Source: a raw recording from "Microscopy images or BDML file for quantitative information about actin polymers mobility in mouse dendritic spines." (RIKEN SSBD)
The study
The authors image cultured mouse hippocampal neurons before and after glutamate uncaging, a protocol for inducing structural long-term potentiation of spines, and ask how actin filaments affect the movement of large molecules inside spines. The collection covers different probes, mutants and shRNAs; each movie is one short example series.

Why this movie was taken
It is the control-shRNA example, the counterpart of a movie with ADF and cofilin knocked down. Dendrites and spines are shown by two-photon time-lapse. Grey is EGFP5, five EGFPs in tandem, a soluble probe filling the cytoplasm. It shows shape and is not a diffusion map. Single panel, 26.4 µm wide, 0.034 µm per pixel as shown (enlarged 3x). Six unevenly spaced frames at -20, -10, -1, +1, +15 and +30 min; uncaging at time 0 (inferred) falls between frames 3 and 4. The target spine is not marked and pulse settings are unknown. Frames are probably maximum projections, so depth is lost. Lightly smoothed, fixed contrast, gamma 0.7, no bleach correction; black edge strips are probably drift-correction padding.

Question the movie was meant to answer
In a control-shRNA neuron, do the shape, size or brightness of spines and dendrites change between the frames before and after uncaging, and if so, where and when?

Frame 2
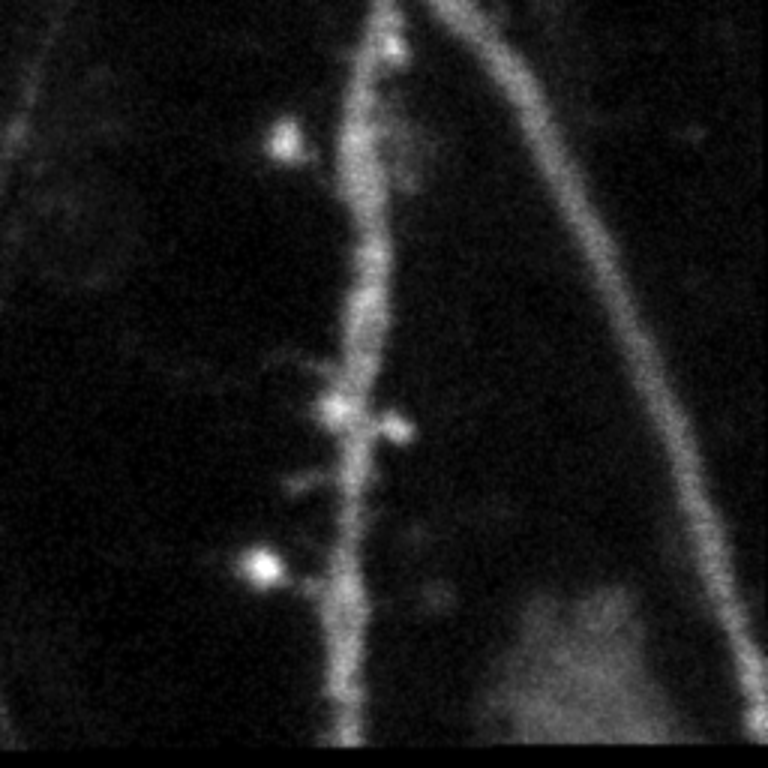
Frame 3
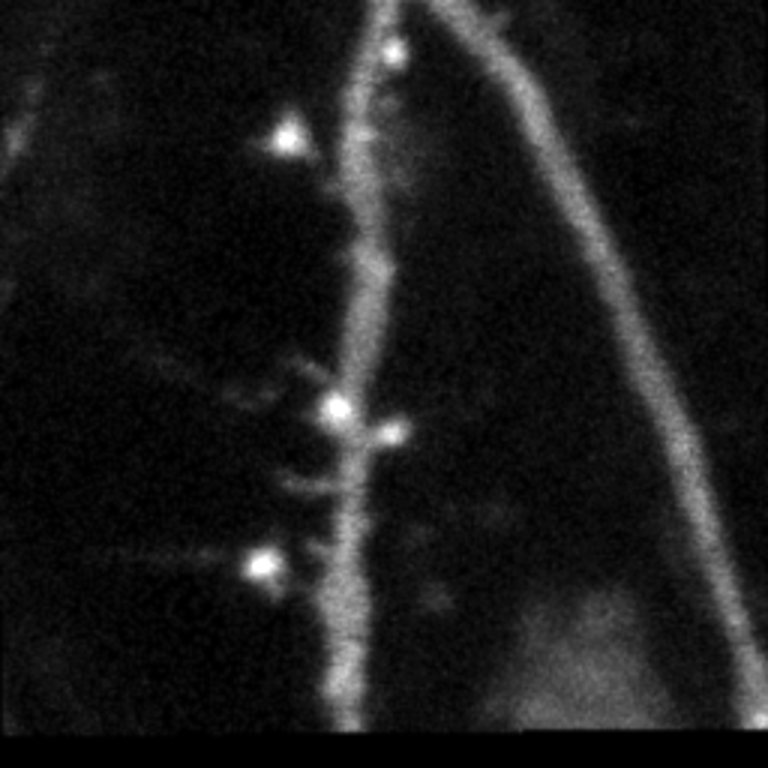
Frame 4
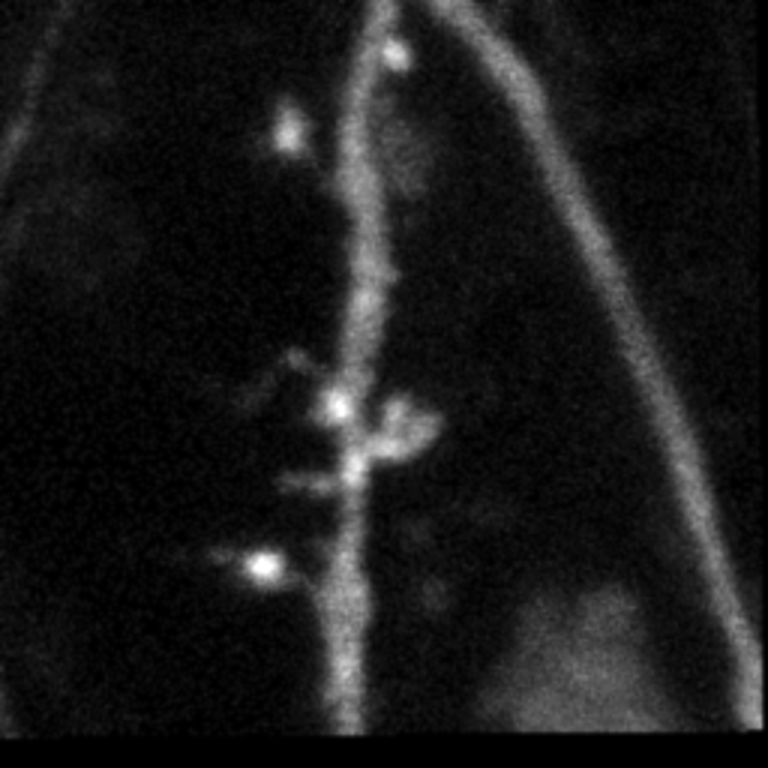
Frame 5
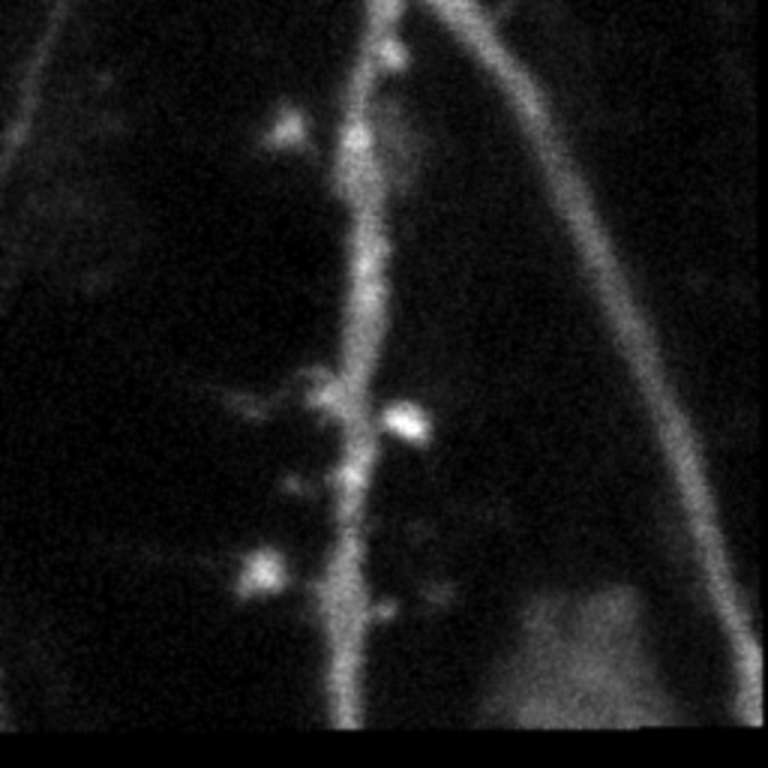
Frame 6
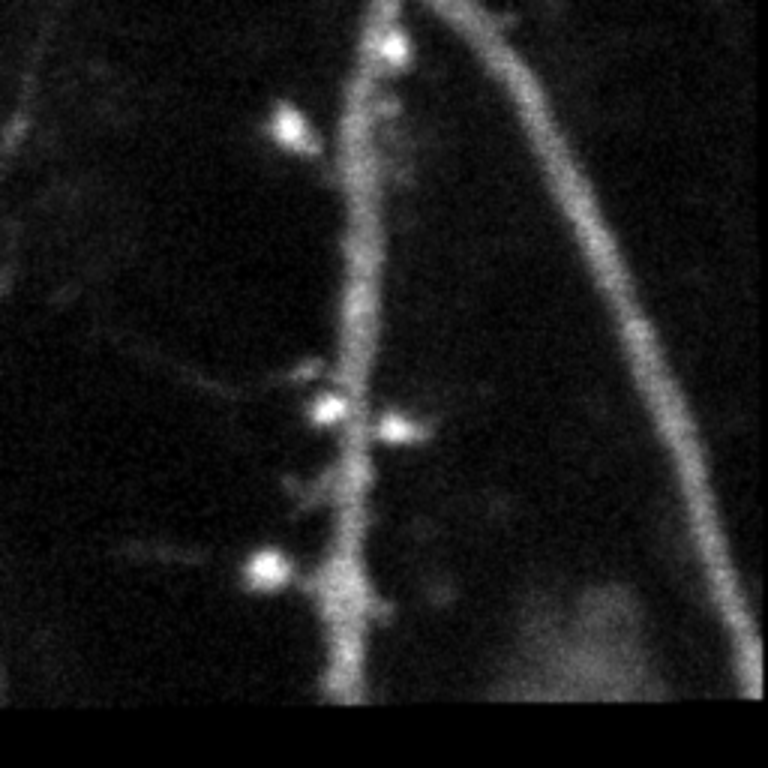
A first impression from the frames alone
The spine enlarges first as a curled, lobed sheet and only later as a compact head. Seen: between -1 and +1 min the single small head becomes a broad structure with several lobes around a dim notch and a wide link to the shaft. By +15 min it is one smooth, bright head with a dim gap toward the shaft. The notes measured the highest summed EGFP5 at +1 min, while the peak brightness rises only later. Established: uncaging causes fast actin-driven enlargement. Inference: the first phase may be ruffle-like spreading at several membrane sites, with tension or contraction then gathering the volume into a thicker head. Exclusion of the large probe by dense actin, or a change of tilt, could give part of this.

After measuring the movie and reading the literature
Stimulated spine spreads irregularly, then becomes compact
One spine, presumably the one stimulated with glutamate, became about three times larger and irregular at the next frame, then smaller, brighter and compact at 15 minutes, but one flattened image series cannot show a true curled sheet or active gathering, and an unstimulated neighbour also brightened and tightened on its own.

Two limits come first. The data cannot show a sheet or active gathering, because there is no depth, no actin or membrane label, and nothing between +1 and +15 min. And the one available test of gathering went against it: an unstimulated neighbour brightened 1.55-fold at nearly constant summed signal before uncaging, much like the target's 1.52-fold rise afterwards.

What is firm is the enlargement. One spine on the control dendrite is a small smooth head of about 1.2-1.3 square micrometres in projection before uncaging. At +1 min it covers 3.8, with a bright ridge continuous with the shaft and a dimmer irregular spread; at +15 min it is a compact bright head of 2.45; at +30 min it is 1.8, with a dim outer tail. This happened in 1 of 1 presumed target and 0 of 3 other measured control heads. Across both movies, none of 35 steps in seven unstimulated heads reached 1.5-fold growth at the same threshold, against 3.3-fold for the target; at a higher threshold one did, at 1.73. Its timing and selectivity make it very likely the unlabelled target (inference).

The shape description is only partly secure. A dim interior between an upper and a right lobe is visible, but noise simulations leave the lobe number open. Maximum projection of a moving or tilted spine could produce the lobes and the later compaction, though not the growth in signal. The gap to the shaft at +15 min already appears at -20 min.

From +1 to +15 min projected area falls 36% and summed signal 11%. But unstimulated sums varied from 0.72- to 1.81-fold per step, so this is not evidence that volume was conserved.

The ADF/cofilin knockdown movie is a weak echo: a dim skirt at +1 min, gone at +15 min, visible only at a low threshold, with signal falling 26% and no brightening. Two examples cannot tell whether knockdown alters shape.

The nearest opened paper reports transient enlargement, a plateau and lasting head concavity after uncaging in cultured neurons (PMC6427002). A model predicts asymmetric growth. Only the irregular-then-compact order in one spine is left as new. The source paper could not be found.

Verdict: ordinary early structural potentiation with an irregular first shape (about 70%); a distinct spread-then-gather program about 8%. Fast z-stacks with membrane and actin labels in many spines would decide.

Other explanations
1. Reorientation or focus change making the second step (about 15%, alone or contributing): a broad head seen face-on and then edge-on loses area and gains brightness. For: area 0.64x with sum 0.89x and peak 1.52x; the unstimulated neighbour's 0.80x, 0.99x, 1.55x step shows such changes occur without stimulation. Against: tilt alone should not triple the summed signal at the first step. Not excluded for the second.
2. Motion of the growing spine between z-slices or scan lines (about 8%): maximum projection would superimpose positions as lobes. For: the spine is probably changing fast near +1 min. Against: nearby structures are not doubled, so whole-field motion is unlikely. Spine-only motion is not excluded.
3. Overlapping separate protrusion (about 5%). For: thin mobile processes exist on this dendrite. Against: continuous with the spine base, absent in frames 1-3, gone by frame 5.
4. Exclusion of EGFP5 by dense actin making the dim interior (about 2% as main cause): untestable without a small dye.
5. Noise as source of individual lobes: not dismissed, but cannot produce the enlargement.

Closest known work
Nearest: PMC6427002 (Nat Commun 2019, passages opened). 3D-SIM of cultured hippocampal neurons with glutamate uncaging in Mg-free solution. Same: a large transient volume increase followed by a stable plateau (Fig. 4a) and more concavity of the stimulated head. Differs: true 3D surfaces, several spines, and concavity that PERSISTS for more than an hour rather than resolving into a smooth head; it was attributed to synaptic adhesion. Two-photon blur could hide persistent concavity here. Left as new: only the irregular-then-compact order in one spine.
PMC10928477 (eNeuro 2024, passages opened): 3D actin/membrane model with asymmetric shape changes for sLTP; cites a transient increase in the first 4-7 min and up to 390%. Differs: simulation, not this sequence.
PMC9895827 (review, passages opened): cites Ueda and Hayashi 2013 (spinules after two-photon uncaging, a gradual increase) and Richards 2005 (glutamate-induced protrusions). Differs: thin protrusions, no compaction.
PMC5011767 (Sci Rep 2016, passages opened): separates early (1-2 min) and late (15-60 min) enlargement; early part needs cofilin phosphorylation. Differs: volume, not outline.
PMC7078677 and PMC7889935 (search openings only): actin models of spontaneous shape fluctuation.

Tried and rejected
Global drift as cause: rejected (at most 0.6 px). Whole-field motion or defocus as cause of the enlargement: rejected, since other heads and dendrite widths do not triple. Threshold and gamma choice: control order unchanged over three thresholds and two gammas, but the knockdown compaction vanishes at 0.60 with gamma inverted. Compaction with near-constant signal as a stimulus-specific sign: rejected, because an unstimulated neighbour showed a like change before uncaging. Fixed-box measurement of the upper-left head: clipped, remeasured. First knockdown mask included shaft, remade. Counting maxima as proof of lobes: rejected. Dip-depth test: borderline and model-dependent. One script failed on a library attribute.

